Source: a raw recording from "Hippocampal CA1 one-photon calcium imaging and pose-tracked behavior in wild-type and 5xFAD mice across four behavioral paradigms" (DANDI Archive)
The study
The authors collected miniscope recordings from dorsal hippocampal CA1 of freely moving mice in three kinds of open field and a contextual fear task, some with 5xFAD mice or MK-801, for asking how CA1 cells represent place, movement, objects and context.

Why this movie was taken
It is one of many recordings, not chosen for its content. Wild-type female H14, 6 months old, explores a 44 x 44 cm arena with four fixed objects, day 4 of 4; no drug is listed. GCaMP6s brightens as calcium rises in active neurons. Left: fluorescence through a GRIN lens, fixed contrast. Right: local dF/F above each pixel's 30th percentile, diffuse background subtracted, black 0 to white +31.9%; field-wide changes show only on the left. The 59.43 s excerpt starts 318 s into the session; 178 frames, each averaging 10 (about 0.34 s), so fast events are blurred. Pixels 2.12 µm; authors' motion correction; lossy compression leaves blocky texture. Scored: object 1 at 31.2-32.4 s; object 4 at 20.1-20.8 and 49.2-49.9 s; rearing 0.2-1.0 s; longest centre stay 29.3-43.6 s; corner at start and end. Mean speed 1-13 cm/s.

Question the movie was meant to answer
Which CA1 cells change fluorescence, when and where, and does this relate to the mouse's position, speed or object visits?

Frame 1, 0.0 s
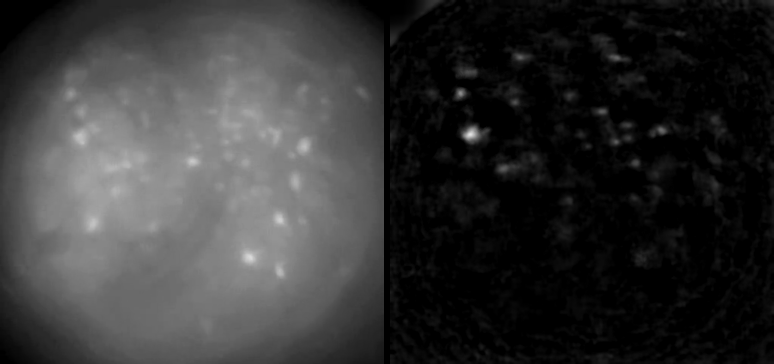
The field is a sheet of dorsal CA1 neurons, probably mostly pyramidal cells, seen through a GRIN lens as the mouse explores. CA1 pyramidal cells integrate input from CA3 and entorhinal cortex. When one fires, especially in a burst, calcium enters through voltage-gated channels and binds GCaMP6s, which brightens within a fraction of a second and dims over a second or more. Fluorescence therefore reports recent firing, smeared in time. In other work, many of these cells fire in particular places, and some are influenced by speed or objects, so only a small, changing subset should be active at any moment. This recording asks whether that turnover follows the mouse's path, speed and object visits on its fourth day.

At the start, with the mouse almost still in a corner and just before a scored rear, activity is sparse. One cell carries by far the strongest calcium signal, while perhaps fifteen to twenty others are weakly above their own baselines; some of these may be fading from earlier firing, and the faint streaked ones may be dendrites or cells out of focus. Several cells bright in raw fluorescence have almost no dF/F, so they are near their usual level: resting brightness, perhaps from high indicator expression, does not mean current firing. One frame cannot link the active cell to the corner or to rearing.

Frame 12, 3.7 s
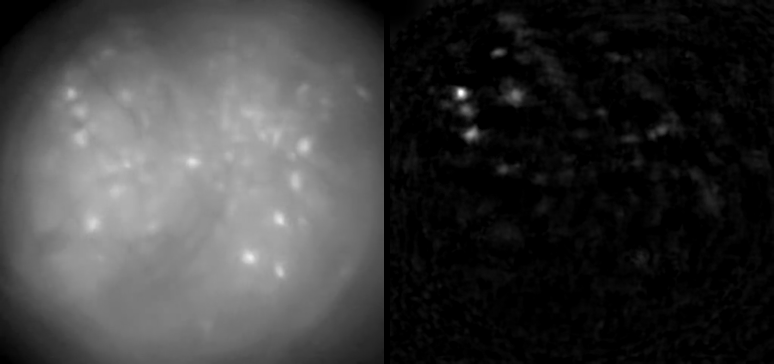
The active set is turning over, one cell at a time. The cell that dominated at the start stays bright through the scored rear, then dims slowly. Its near neighbour brightens steeply between about 1.3 and 2.0 s, after the rear has ended but while the mouse is still in the corner, and remains the strongest. By 3.7 s a third cell between them has joined, along with a broader, softer signal nearby that may be a cell out of focus. The fast rise fits a burst of firing; the plateau suggests repeated firing. The first cell's fall, from about 29% to 18% over three seconds, is also slower than virally expressed GCaMP6s after a response in visual cortex, where the half-decay averaged 0.5 s (PMC4177405), so its firing probably tapered off instead of stopping.

Place cells handing over would look like this, but one pass cannot show it. In other work, neighbouring CA1 place cells have unrelated field positions (PMC12933062), so their closeness is probably chance. The whole field also brightens from 3.0 s while many weak dF/F spots fade. The mouse has just left the corner (2.8 s) and gone from about 1 to 13 cm/s, so this may be movement-related neuropil activity or blood volume; a focus shift is also possible.

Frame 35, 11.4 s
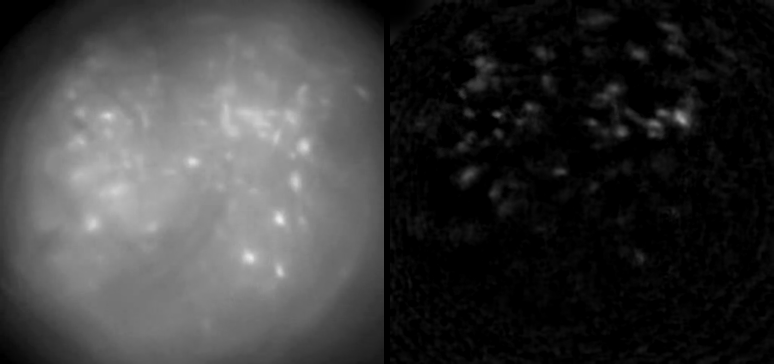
The active population shifts first between neighbouring cells, then broadens to a second group. The cell that had just joined becomes the strongest by 5.0 s as its partner dims, and by 7.4 s a cell just beside them takes over, having been weak at 6.4 s, so its rise takes about a second or less. It then fades over several seconds, consistent with declining firing plus slow GCaMP6s decay.

From 8.7 s many cells are moderately active at once, and by 10.1 s a cluster across the field has brightened, holding at 11.4 s as the first group wanes. The unchanged, sharp resting-bright cells argue against a large focus shift. The soft or linked signals probably mix deeper cells, neuropil and perhaps dendrites, so they cannot be counted as separate neurons.

No object visit or rear is scored here. The handovers happen while the mouse moves along the wall, and the broadening comes just after it enters a corner (8.4 s) and slows from 11 to about 1 cm/s. The new location or the halt could recruit these cells; in other work, CA1 ensembles fire together in immobility as well as locomotion (PMC12517686). One arrival cannot separate the two.

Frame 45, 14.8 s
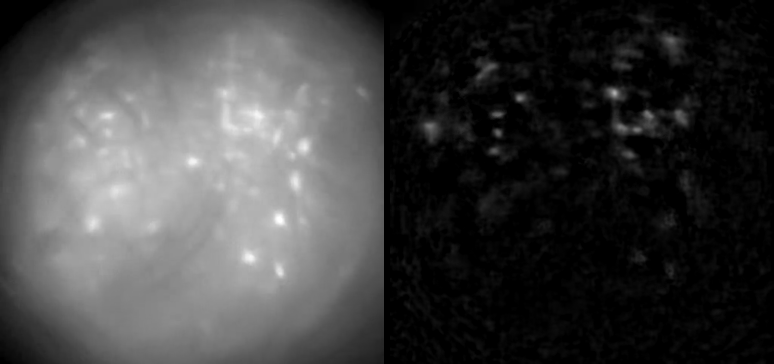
The active set keeps turning over one cell at a time, now on both sides of the field, while the broad recruitment thins. The strongest cell at 11.4 s fades over about two seconds. Meanwhile, across the field, one cell rises between 11.4 and 12.4 s, then declines to about half its peak by 14.8 s: probably a short run of spikes followed by calcium clearance and slow GCaMP6s decay. Another cell strengthens by about 14.1 s, followed by a softer signal at the field's far edge, perhaps a deeper cell. A few weaker neighbours stay active throughout, so cells differ in how long they fire.

From about 13 s the whole field brightens again as some weak local signals fade, as it did near 3 s. Both times the mouse has just left a corner (13.0 s here) and sped up, from about 1 to 8 cm/s. That suggests a shared movement-related signal, neuropil or blood volume, rather than synchronous firing, and several resting-bright cells gain only faint dF/F with it. With no object visit or rear scored, the single cell's rise at 11.4-12.4 s comes before the mouse leaves the corner, so leaving cannot have triggered it.

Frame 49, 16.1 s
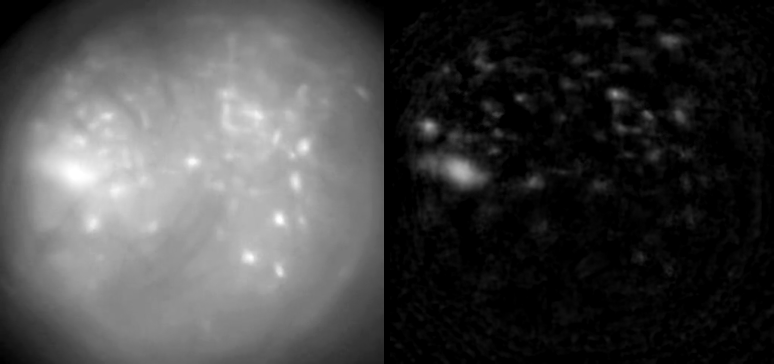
A large, soft patch of tissue near the field's edge lights up abruptly while the compact cells change only gradually. It is not evident at 15.4 s, clear at 15.8 s, and the strongest signal by 16.1 s, in raw fluorescence as well as dF/F. That onset fits a burst-driven calcium rise, but the patch spans several of the nearby cell bodies. The source is probably one strongly active neuron or its dendrites outside the focal plane, blurred by scatter, although several cells or a spreading local calcium event could look similar. The resting-bright cells stay sharp, so a focus shift is unlikely.

The edge cell just beside it brightens over the same second and looks more compact, which weakens my suggestion that it lies deeper. The column of three small cells fades, as expected when firing stops and calcium clears.

No object visit or rear is scored here, but the mouse is crossing the edge of the centre zone (14.9-16.2 s). The patch lights about a second after it enters, so a position along that path could be the trigger; one crossing cannot show it.

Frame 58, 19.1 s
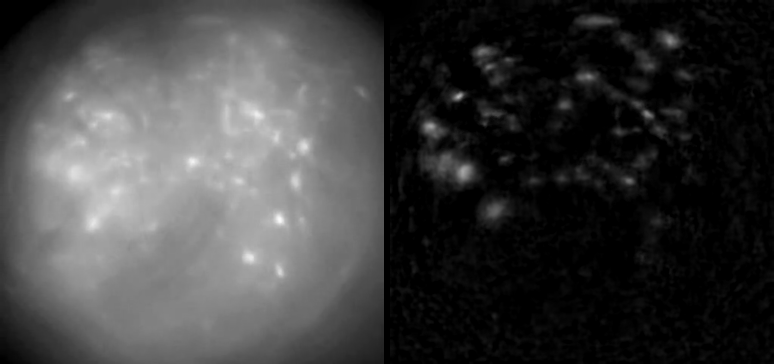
The large active patch peaks near 16.8-17.1 s, when the mouse is back by the wall, then declines to about half by 19.1 s as new cells join. As it dims, it separates into a compact cell that stays bright and a more diffuse signal beside it that falls faster. I favoured a single neuron earlier, but at least two sources now look more likely, probably a cell near focus overlapping a deeper cell or dendrites. The fall fits firing that declined while calcium cleared.

By 18.5 s a small, sharp cell near the same edge has switched on, about 0.5 s after the mouse re-enters the centre (17.6 s). A soft round source below the patch keeps brightening to 19.1 s, probably a deeper neuron starting to fire. A compact cell near the middle of the field begins to rise at 18.8 s. Across the field, a thin oblique line strengthens gradually; it could be a dendrite or a vessel edge.

This recruitment follows entry to the centre and precedes the scored object 4 visit (20.1 s) by more than a second, so approach, position or speed could drive it, but contact cannot.

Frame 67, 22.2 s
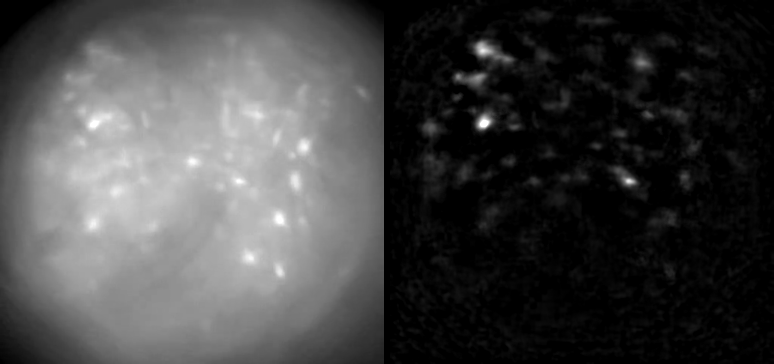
CA1 activity passes to a new subset around the object 4 visit (20.1-20.8 s), but no cell follows the visit exactly. The cell near the middle of the field that began to rise at 18.8 s, over a second before the visit, keeps climbing until 20.5 s. It is strong through the visit and dims only slightly by 22.2 s. This fits firing on approach that continued for a while, with GCaMP6s decay stretching the tail. Meanwhile the edge group and the soft round source fade, so that source's rise was brief.

On the edge-group side, a compact cell still near baseline at 20.5 s is rising by 20.8 s, as the visit ends, and is the strongest by 22.2 s, in raw fluorescence too. Its rise over more than a second suggests sustained firing as the mouse leaves the object. A cell nearer the margin climbs more slowly, with a short streak that may be a dendrite or a second cell.

The mouse has been in the centre zone since 17.6 s, moves at about 9 cm/s and leaves for the wall at 21.9 s. Place, speed or the object could each drive this sequence; a single visit cannot separate them.

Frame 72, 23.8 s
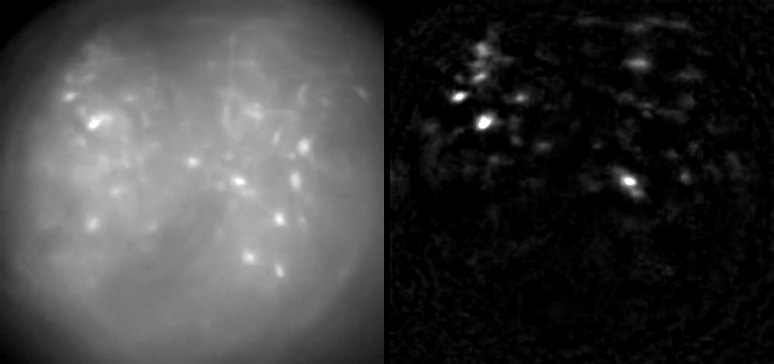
Firing concentrates in a few compact cells while the shared background fades. On the edge-group side, a small cell is only weakly active at 22.5 s, then clear by 22.8 s and bright by 23.2 s, before levelling off. It sits at the same spot as the sharp cell that switched on near 18.5 s, so it is probably the same neuron firing again. Its larger neighbour stays at the top of the dF/F range throughout, so it is probably still firing, while the soft source nearer the margin wanes.

The mid-field cell brightens again from 22.5 to 23.5 s. My reading of its slight dimming as mostly an indicator tail is therefore incomplete: it must have resumed or increased firing. Doing so about two seconds after the object 4 visit argues against a signal limited to contact.

The mouse was briefly by the wall (21.9-22.6 s) and re-entered the centre at 22.7 s. Both cells rose in the second or so after the first centre entry (17.6 s), sagged before or during the wall excursion and rose again as the mouse returned. That fits a position signal better than contact, though two entries cannot prove it.

Raw fluorescence falls across the field as these cells strengthen, so their activity is separable from the shared neuropil or blood-volume signal.

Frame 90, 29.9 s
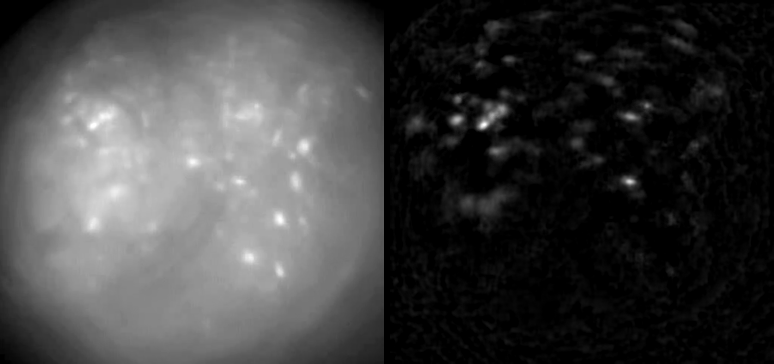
Two cells wind down slowly while others are recruited in turn. The larger edge-group cell and the mid-field cell dim over about six seconds yet stay visible at 29.9 s. GCaMP6s decay after a single burst should be faster, so both probably kept firing at a falling rate. The small cell beside the edge-group pair fades, with a partial recovery near 27 s.

As the mouse heads back to the wall (24.3 s), new cells join. One rises between 23.2 and 24.5 s and halves within about three seconds; it occupies the spot of the cell that fired at 11.4-12.4 s, probably the same neuron in a different part of the arena. A cell across the field and another near the margin follow by 25-26 s. An arc next to the larger cell appears by 24.8 s and persists; it could be weaker neighbours or a dendrite.

Between 28.9 and 29.9 s, several compact sources cluster around the larger cell, and a broad, soft patch farther along the same side brightens in raw fluorescence too. The patch probably mixes deeper cells and neuropil, and background subtraction may understate it. This recruitment brackets the start of the long centre stay at 29.3 s and precedes object 1 contact, so a new position could drive it, but one entry cannot separate place from speed or chance.

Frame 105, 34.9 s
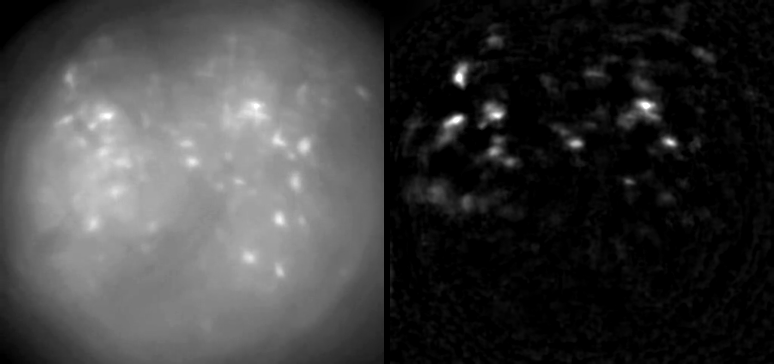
CA1 recruits a broad ensemble in about a second and then largely holds it, unlike the earlier one-by-one turnover. By 30.9 s, just before the object 1 visit (31.2-32.4 s), an edge cell, a stacked pair beneath the main cluster, a central cell and a group across the field have all brightened. Two further cells, one beyond the edge cluster and one in the group across the field, climb to strong signals by about 32.2 s. Another on the far side follows, clear by 33.2 s.

Most remain bright at 34.9 s, over two seconds after the visit, so repeated firing probably supports them, beyond GCaMP6s decay. The stacked pair fades from about 31 s, but one of its members recovers by 34.6 s, and the central cell also dips and rises again, so these two must have fired anew after contact ended. The mid-field cell continues its decline, and the soft patch extends toward the margin before weakening.

Early members lead the visit and late ones outlast it, so contact alone does not explain the ensemble. A sustained position in the centre fits better, but slower movement (about 3 cm/s from 30 s, down from 8) or nearby object cues could contribute.

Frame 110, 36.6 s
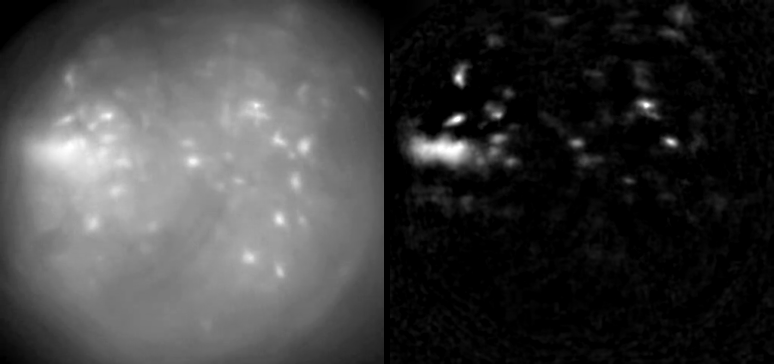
A broad band of tissue near the field's edge becomes the strongest calcium signal while the centre-stay ensemble persists but weakens. It starts faintly at 35.6 s beneath the elongated edge cell and its streak, is clear along most of its length by 35.9 s, and still climbs at 36.6 s, in raw fluorescence too. It mostly brightens in place, with slight extension inward, which argues against a slow travelling calcium wave. A rise lasting about a second suggests continued firing. The band is several cell bodies wide, so it probably combines out-of-focus neurons, dendrites and local neuropil; one very active deep cell blurred by scatter is also possible. Sharp resting-bright cells make a focus shift unlikely.

The main-cluster cell and several cells across the field dim modestly, while one of the stacked pair brightens again. The lower soft patch fades, perhaps partly through background subtraction.

The mouse remains in the centre without a scored object visit, so centre occupancy alone does not explain the band's timing; exact position or speed might.

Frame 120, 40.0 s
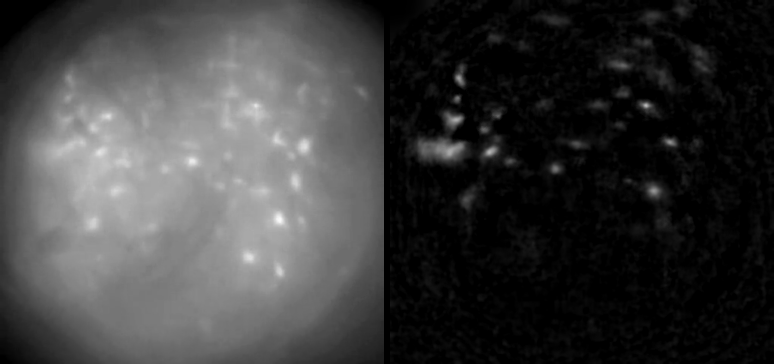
The centre-stay ensemble gives way to a new, sparser set while the broad band winds down. The band holds near its peak until about 37.3 s, then fades in place to roughly half strength by 40.0 s. It dims without a travelling front, which fits falling firing plus calcium clearance and slow GCaMP6s decay and again argues against a spreading wave. Its marginal end falls further than its inner end, so it probably combines at least two co-active sources instead of one blurred cell.

A small cell between the two edge cells switches on by about 37.6 s, then weakens, probably after a short burst. It lies where the small sharp cell fired near 18.5 and 23 s, so it is probably that neuron again. Near mid-field, a cell barely detectable at 38.3 s is clear by 38.9 s, together with a soft round source across the field, perhaps a deeper neuron; both persist. A compact cell beside the band's inner end strengthens more gradually, in raw fluorescence too, so it is not merely unmasked as the band fades. Older ensemble members dim.

This turnover within one centre stay, with no object visit, weakens a simple "centre" signal; finer position or speed could drive it.

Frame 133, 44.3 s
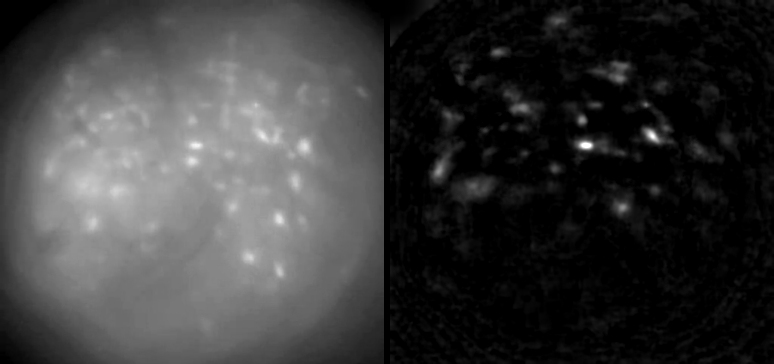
CA1 hands activity to a new ensemble before the mouse first steps out of the centre. Little changes until about 40.6 s. Then the broad band and the compact cell at its inner end fade, as firing falls and calcium clears, while other cells are recruited. Across the field, a cell faint at 41.3 s is strong by 42.3 s, a rise that fits a burst, and it is only modestly dimmer by 44.3 s, so firing probably continued.

A central cell climbs from a weak signal near the same spot to very bright by 43.0 s, in raw fluorescence too, and stays strong. A rounder neighbour switches on with it but starts to fade. Near the margin, an oblique source and a soft patch replace the band. They are probably different neurons or dendrites, since they occupy different tissue.

The centre stay ends at 43.6 s, so recruitment leads the exit by over a second, and the mouse is back in the centre at 44.0 s. Crossing that boundary therefore cannot have triggered it. Mean speed stays at 2-3 cm/s throughout, so a large speed change is unlikely too; a small change of position or heading remains possible.

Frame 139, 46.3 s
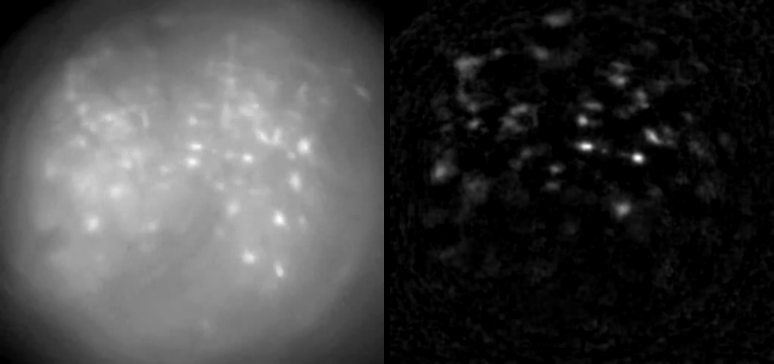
CA1 keeps the ensemble recruited before the centre exit as a slowly declining core, while new cells join. The very bright central cell dims only modestly over two seconds, slower than expected after one burst, so it probably kept firing at a falling rate. Its small round neighbour stays active. Across the field, the previously strong cell fades further, as do the oblique source and soft patch near the margin.

Between 45.7 and 46.3 s, a compact cell goes from faint to the strongest signal, in raw fluorescence too, which fits a fresh burst. A faint beaded line runs from the central cell toward it; this could be a process or weak cells, and does not show a connection.

A diffuse patch near the opposite edge appears by 45.0 s and later extends along that edge, as raw fluorescence brightens regionally. Deeper cells and neuropil probably contribute.

The mouse leaves the centre for good at 44.9 s, is in a corner at 45.1-45.6 s and then moves off along the wall. The diffuse patch appears around that exit, and the compact cell ignites just after the corner, about three seconds before object 4 contact, so position or the start of movement could drive it, but contact cannot.

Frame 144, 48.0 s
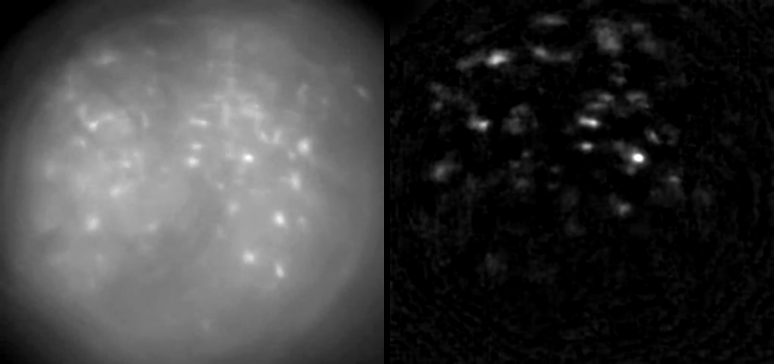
CA1 sustains one strongly active cell while neighbouring sources replace one another. The compact cell that had just become strongest brightens further by 47.3-48.0 s, in raw fluorescence too, so it is probably still firing and not just showing the tail of one burst. The central cell dims over the same period. Its round neighbour's signal becomes elongated as an adjoining part brightens, which fits a second cell joining or a process of the same cell.

Near the opposite edge, one source peaks at about 46.7-47.0 s, then fades as another beside it becomes stronger. Their positions stay fixed, favouring successive firing over a moving calcium wave, although the faint arc linking them could be dendrite or blurred neuropil. A diffuse patch emerges near the margin. Further inward, a compact cell rises between 46.7 and 47.7 s at the place, within about 3 µm, where the strong edge-group cell lit up as the first object 4 visit ended. It is probably the same neuron, though its outline is blurred by neighbours.

Shared raw fluorescence falls, so these gains are local. The mouse is moving along the wall (45.6-49.2 s) at about 7 cm/s, over a second before object 4 contact: approach, position or speed could drive them, but contact cannot.

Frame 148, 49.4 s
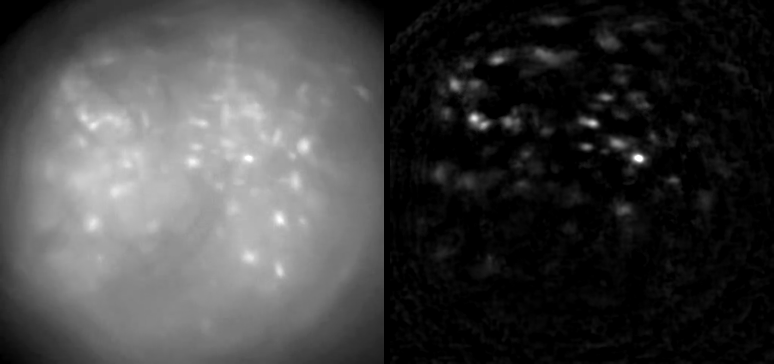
CA1 keeps its strongest cell active while recruiting a small group across the field as the mouse reaches object 4. The strongest cell holds near its peak throughout, so firing probably continues, while the long-active central cell changes little and the edge cell fades.

Across the field, a source beside an already active compact cell brightens from 48.3 s and is the brighter of the pair by 49.4 s. This gradual rise suggests accumulating spikes in an adjoining neuron, or in another part of the same one. Toward the margin, a faint patch resolves into a compact source at 49.4 s, when a soft neighbour of the strongest cell also brightens.

Raw fluorescence rises again, mostly on the newly recruited side, so local neuropil or blood volume may contribute. The pair leads contact (49.2 s) by almost a second, favouring approach, position or speed. The later two coincide with contact onset, but the mouse enters the centre zone at the same moment, so object and place cannot be separated here.

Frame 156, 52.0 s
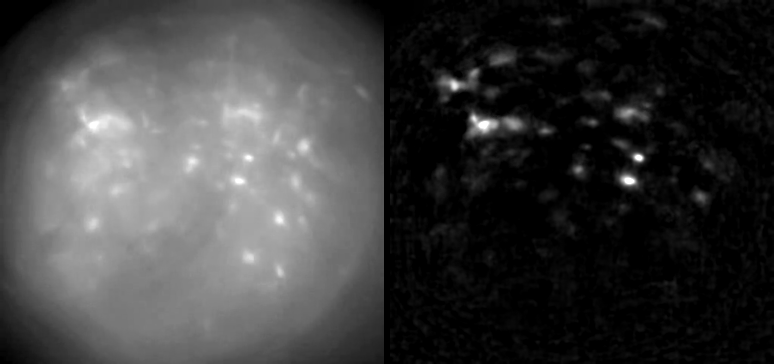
CA1 brings back two strong cells of the first object 4 visit during and just after the second (49.2-49.9 s), while other cells active on approach decline. Beside the long-dominant cell, a compact neuron starts to rise at 49.3-49.7 s, during contact, is clear by 50.4 s and passes it by 51.7-52.0 s, in raw fluorescence too. That climb fits repeated spikes adding calcium faster than GCaMP6s dims. Its position and outline match the mid-field cell of the first visit to about 1 µm. The older cell beside it holds, so it is probably still firing.

Across the field, the compact member of the approach-related pair brightens again from 50.7 s and by 51.7 s overtakes its partner, widened by neighbours or dendrites. It lies where the edge-group cell lit up as the first visit ended, so it is probably that neuron. The margin source keeps rising until about 51.0 s, then dims. An elongated signal above the strongest cells follows by 51.7 s.

The mouse is in the centre zone around both visits, and the mid-field cell was silent for most of the long centre stay's second half, so a place near object 4 or the object itself fits better than "centre". Its first rise led contact by over a second and this one did not, so contact is not the common trigger.

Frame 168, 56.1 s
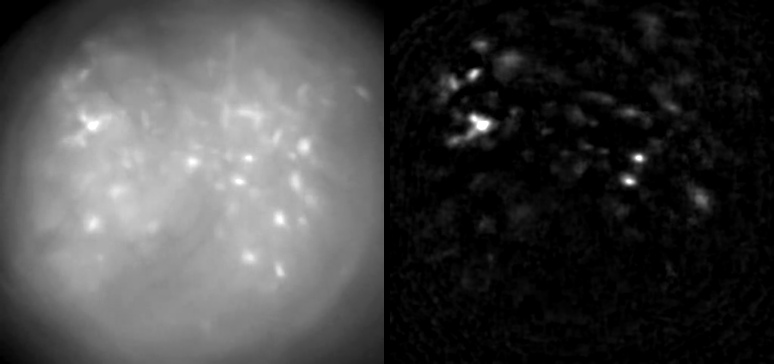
CA1 reshapes the active group across the field, while the compact pair active around object 4 winds down only slightly. The broad source stays strong, but its inner neighbour fades from 52.0 s and is almost gone by 54.1 s. Over the same period an oblique arm lights up on the marginal side, from the body outward: its inner part, already weakly active, is strong by 53.0 s, while its outer end, about 40 µm farther, appears only at 53.7 s and peaks near 54.7 s. Spikes invade dendrites within milliseconds, so this delay argues against one burst filling one process. The inner part also lies where the cell that dominated the start of the recording sat, so the arm probably includes separate neurons firing in turn, though a slow local calcium spread is possible.

Nearer the margin, one source wanes as a compact neighbour brightens by 54.7 s and peaks about 55.4 s; a diffuse patch nearby broadens, perhaps from deeper cells. Both cells of the compact pair lose little signal and outlast a single burst's decay. A soft source beyond them strengthens by 54.7 s.

No object visit or rear is scored here. The mouse leaves the centre at 52.7 s, runs along the wall at 8-9 cm/s and enters a corner at 55.7 s, so the new recruitment could follow position or speed.

